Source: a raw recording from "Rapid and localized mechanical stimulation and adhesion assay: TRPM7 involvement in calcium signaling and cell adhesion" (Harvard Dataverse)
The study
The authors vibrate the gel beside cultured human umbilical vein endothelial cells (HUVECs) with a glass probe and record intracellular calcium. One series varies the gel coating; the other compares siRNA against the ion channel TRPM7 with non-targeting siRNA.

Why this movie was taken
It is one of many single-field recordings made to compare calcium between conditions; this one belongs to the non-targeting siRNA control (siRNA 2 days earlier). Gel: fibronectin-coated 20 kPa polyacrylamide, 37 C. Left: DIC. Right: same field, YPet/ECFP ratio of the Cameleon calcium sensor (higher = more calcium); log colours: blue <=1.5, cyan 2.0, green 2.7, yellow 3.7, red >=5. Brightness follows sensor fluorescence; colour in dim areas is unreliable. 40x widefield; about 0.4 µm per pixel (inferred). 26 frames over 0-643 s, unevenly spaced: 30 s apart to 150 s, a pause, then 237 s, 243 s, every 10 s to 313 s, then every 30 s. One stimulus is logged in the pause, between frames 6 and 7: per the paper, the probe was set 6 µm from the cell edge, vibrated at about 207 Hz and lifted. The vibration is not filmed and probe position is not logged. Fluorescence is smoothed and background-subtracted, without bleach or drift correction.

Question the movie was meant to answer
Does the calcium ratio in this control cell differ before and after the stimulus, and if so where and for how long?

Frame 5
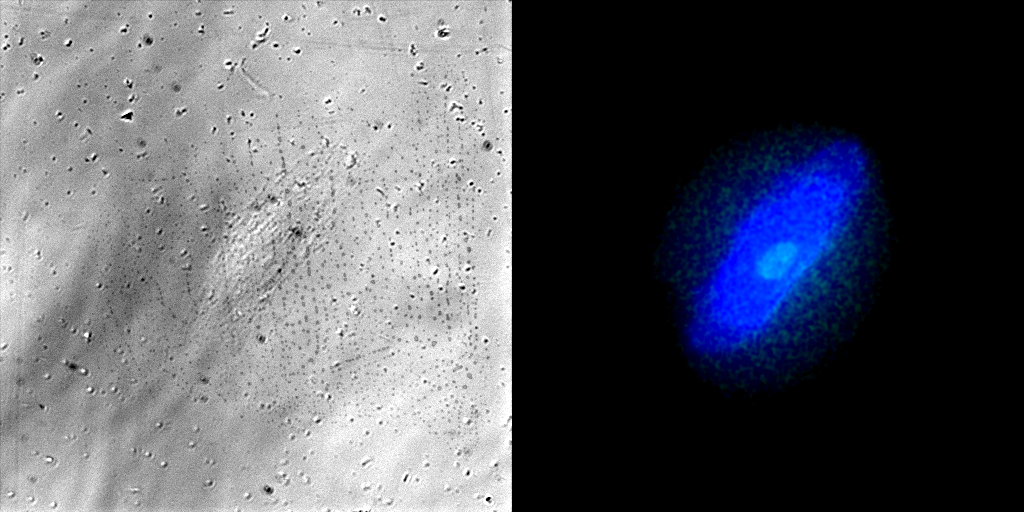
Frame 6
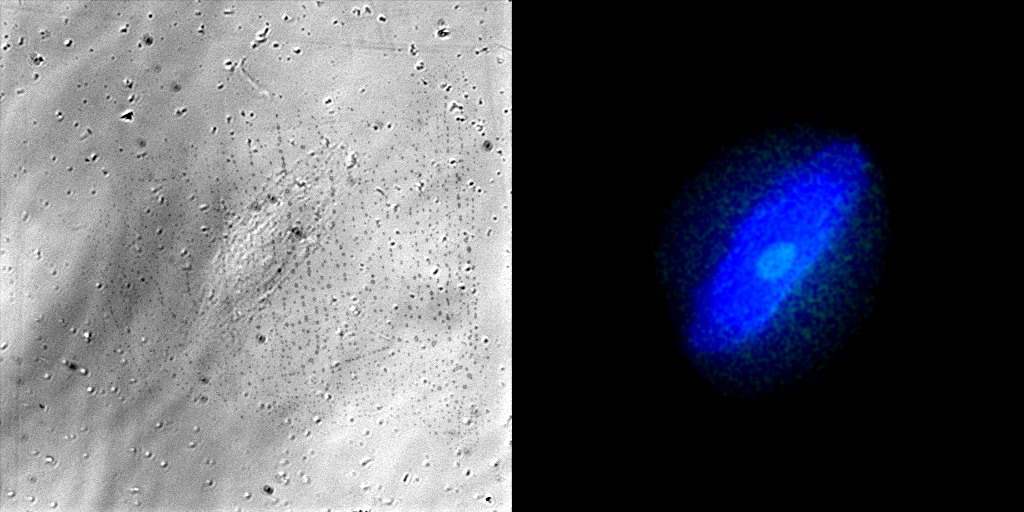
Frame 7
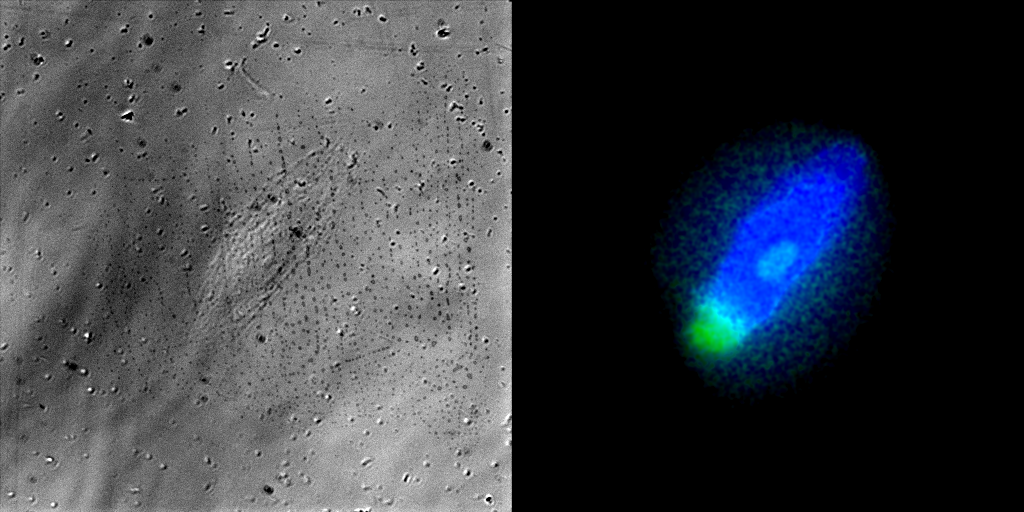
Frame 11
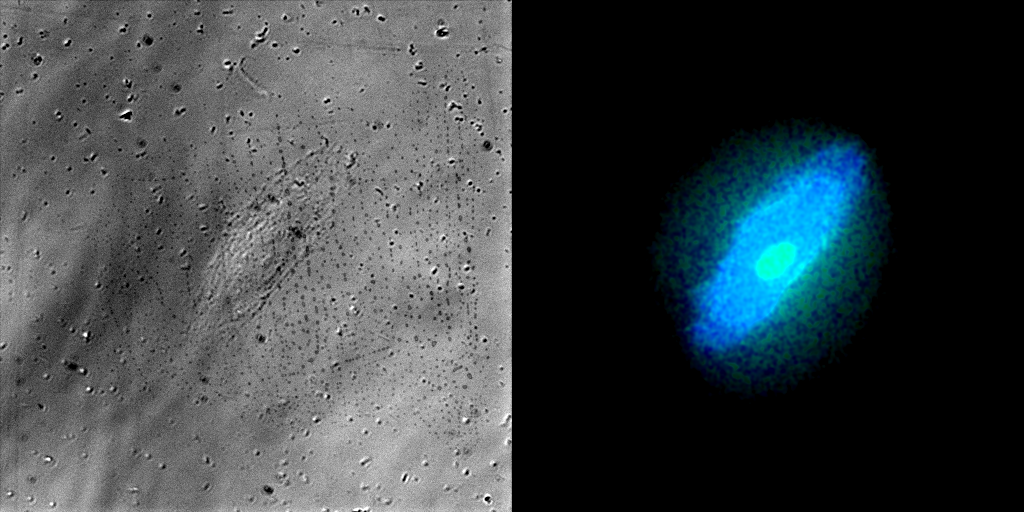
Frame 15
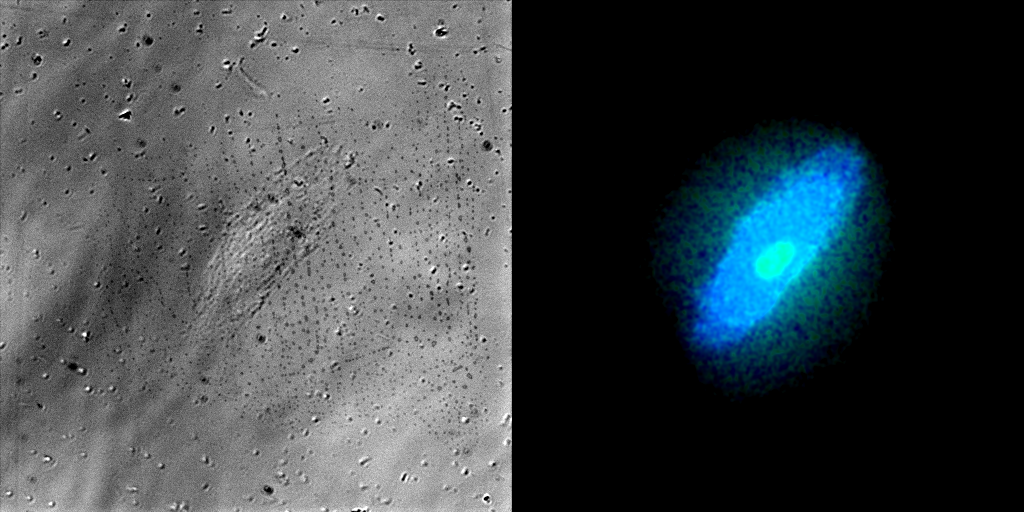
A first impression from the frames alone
A local calcium burst collapses while a weaker cell-wide rise grows beyond what the burst could supply. Seen: one tip is near 2.7 in frame 7 with the body near rest. The tip then falls while body (about 1.85) and probable nucleus (about 2.1) rise and plateau to frame 15. By the earlier notes, the ratio excess summed over the cell roughly doubles as the tip subsides. Inference: spreading alone does not explain this, so a second source (store release, store-operated entry or channels elsewhere) probably joins within seconds and persists for about a minute. Caveats: ratio is not linear in calcium, a near-saturated tip would hide calcium, and a thick body holds more calcium than a thin tip at the same ratio.

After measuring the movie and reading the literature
Local calcium burst, then larger cell-wide rise
After the gel beside one end of a blood-vessel cell was vibrated, calcium first jumped at that end and then rose throughout the cell by more than the first burst appears able to supply, but the movie cannot tell whether the extra calcium came from stores inside the cell or kept entering at the same end.

The test that would decide the mechanism, blocking stores or outside calcium in this cell, cannot be run on these files, and the one positional test available did not decide. A diffusion model with calcium added only at the stimulated tip fits frames 7-11 as well as one with calcium added everywhere. What follows is therefore narrower than the first reader's title suggests.

Seen: after the pause one tapered end of the cell was high (mean ratio 2.16) while the body was near rest. Within 16 s that end fell to body level as cytoplasm, probable nucleus and far end rose to about 1.86, 2.0 and 1.76. The plateau lasted to frames 14-15 and faded over about four minutes. The summed ratio excess rose 2.5-fold from frame 7 to frame 11, well above baseline scatter, and 2.3- to 3.0-fold across masks.

Inferred: the first burst alone does not supply the later rise. Every assumed calibration gave growth by frame 11, from 1.5- to 3-fold, though only 1.16-fold at the harshest setting without the nucleus, and that setting gave no growth in the first 6 s. Conserved spreading with one diffusion constant fits four times worse than models with an added source.

Count: growth followed a local burst in 3 of 4 events, in 3 of 6 movies including this one. The near end also fell to body level in only 2 of the 4. The fourth event stayed within its baseline scatter; one growing case is a TRPM7-siRNA cell near the colour ceiling.

Processing: smoothing, per-frame background subtraction, the 1.5 colour floor and saturated brightness limit the numbers. Background error should be largest in dim areas, whereas the halo rose slightly less than the cell. A uniform ratio gain could mimic the plateau's shape but not the order from tip to far end. Drift and focus were small. The pause hides the first seconds.

Untested: where the added calcium comes from. I favour store release because, in the same cell type under similar gel vibration, thapsigargin and a PLC blocker left mainly local responses (PMC3203865); continued tip entry remains a serious rival.

The source paper describes a rise near the probe with weaker response farther away and measures one region; the passages I read do not discuss a second source. The two-phase scheme was published by the same group in 2011, and endothelial amplification at IP3 receptors is published too. Only a per-frame sum in single cells is left as new, so interest is low.

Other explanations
1. Continued entry at the same tip, spreading fast (about 25%). For: equal fit to a uniform source; small tip rebound in frame 10. Against: almost no gradient by frames 9-11, so it needs a high effective D; drug result in the 2011 paper.
2. Pure redistribution of an under-read burst (about 8%). For: at the harshest unweighted calibration frames 8 and 9 are 0.93 and 1.05 of frame 7; halo light dilutes the thin tip. Against: frame 11 is above frame 7 in every setting; four-fold hidden excess needed; another cell reached ratio about 4, though on another day.
3. Store-operated or other entry across the whole membrane as main early source (about 5%). Not separable from store release here; could hold up the plateau.
4. Artefact: focus, drift, background or a uniform ratio gain (about 2%). For: plateau excess nearly equal in halo and cell. Against: tip-to-far order, size against baseline scatter, decay over about four minutes, not shared by the other movies.

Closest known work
PMC3203865 (Nishitani 2011; opened) is nearest. Same: HUVEC, gel vibrated beside the cell, ECFP/YPet Cameleon, 80% global and 20% local responses; EGTA abolishes most, Gd3+, thapsigargin and U73122 leave mainly local ones; entry then PLC/IP3 then ER release proposed. Differs: lateral vibration, no siRNA, three regions scored, no summed signal in the parts read.
PMC6692577 (opened by keyword). Same: endothelium, local entry then global rise amplified at IP3 receptors. Differs: TRPV4 agonist, intact arteries.
PMC4337650 (opened by keyword). Same: YPet/ECFP sensor, mechanical force, ER release, TRPM7. Differs: stem cells, laser tweezers, no external calcium; bovine aortic endothelial cells did not oscillate.
Left as new: only the per-frame signal sum in single cells.

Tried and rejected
Against my reading, first:
- Source position by diffusion fitting: tip-only and uniform sources fit equally (0.0326 and 0.0330), so my earlier statement that a distributed source was needed is withdrawn.
- Pairwise fits: best D changed with frame pair (20, then 80 um2/s, then none well defined); frames 8-9 alone fit conserved spreading fairly well (0.026 against 0.015).
- Harshest calibration: frame 8/7 = 0.93, frame 9/7 = 1.05, frame 11/7 without nucleus = 1.16. In the D1-C1 second stimulus one setting gave 0.99 for the first interval.
- D1-C1 first stimulus: growth not above scatter.
Rejected as sole cause: drift, focus, mask choice; background error.
Not possible: true sensor-weighted or calibrated calcium, because display brightness saturates and there is no in-cell calibration.

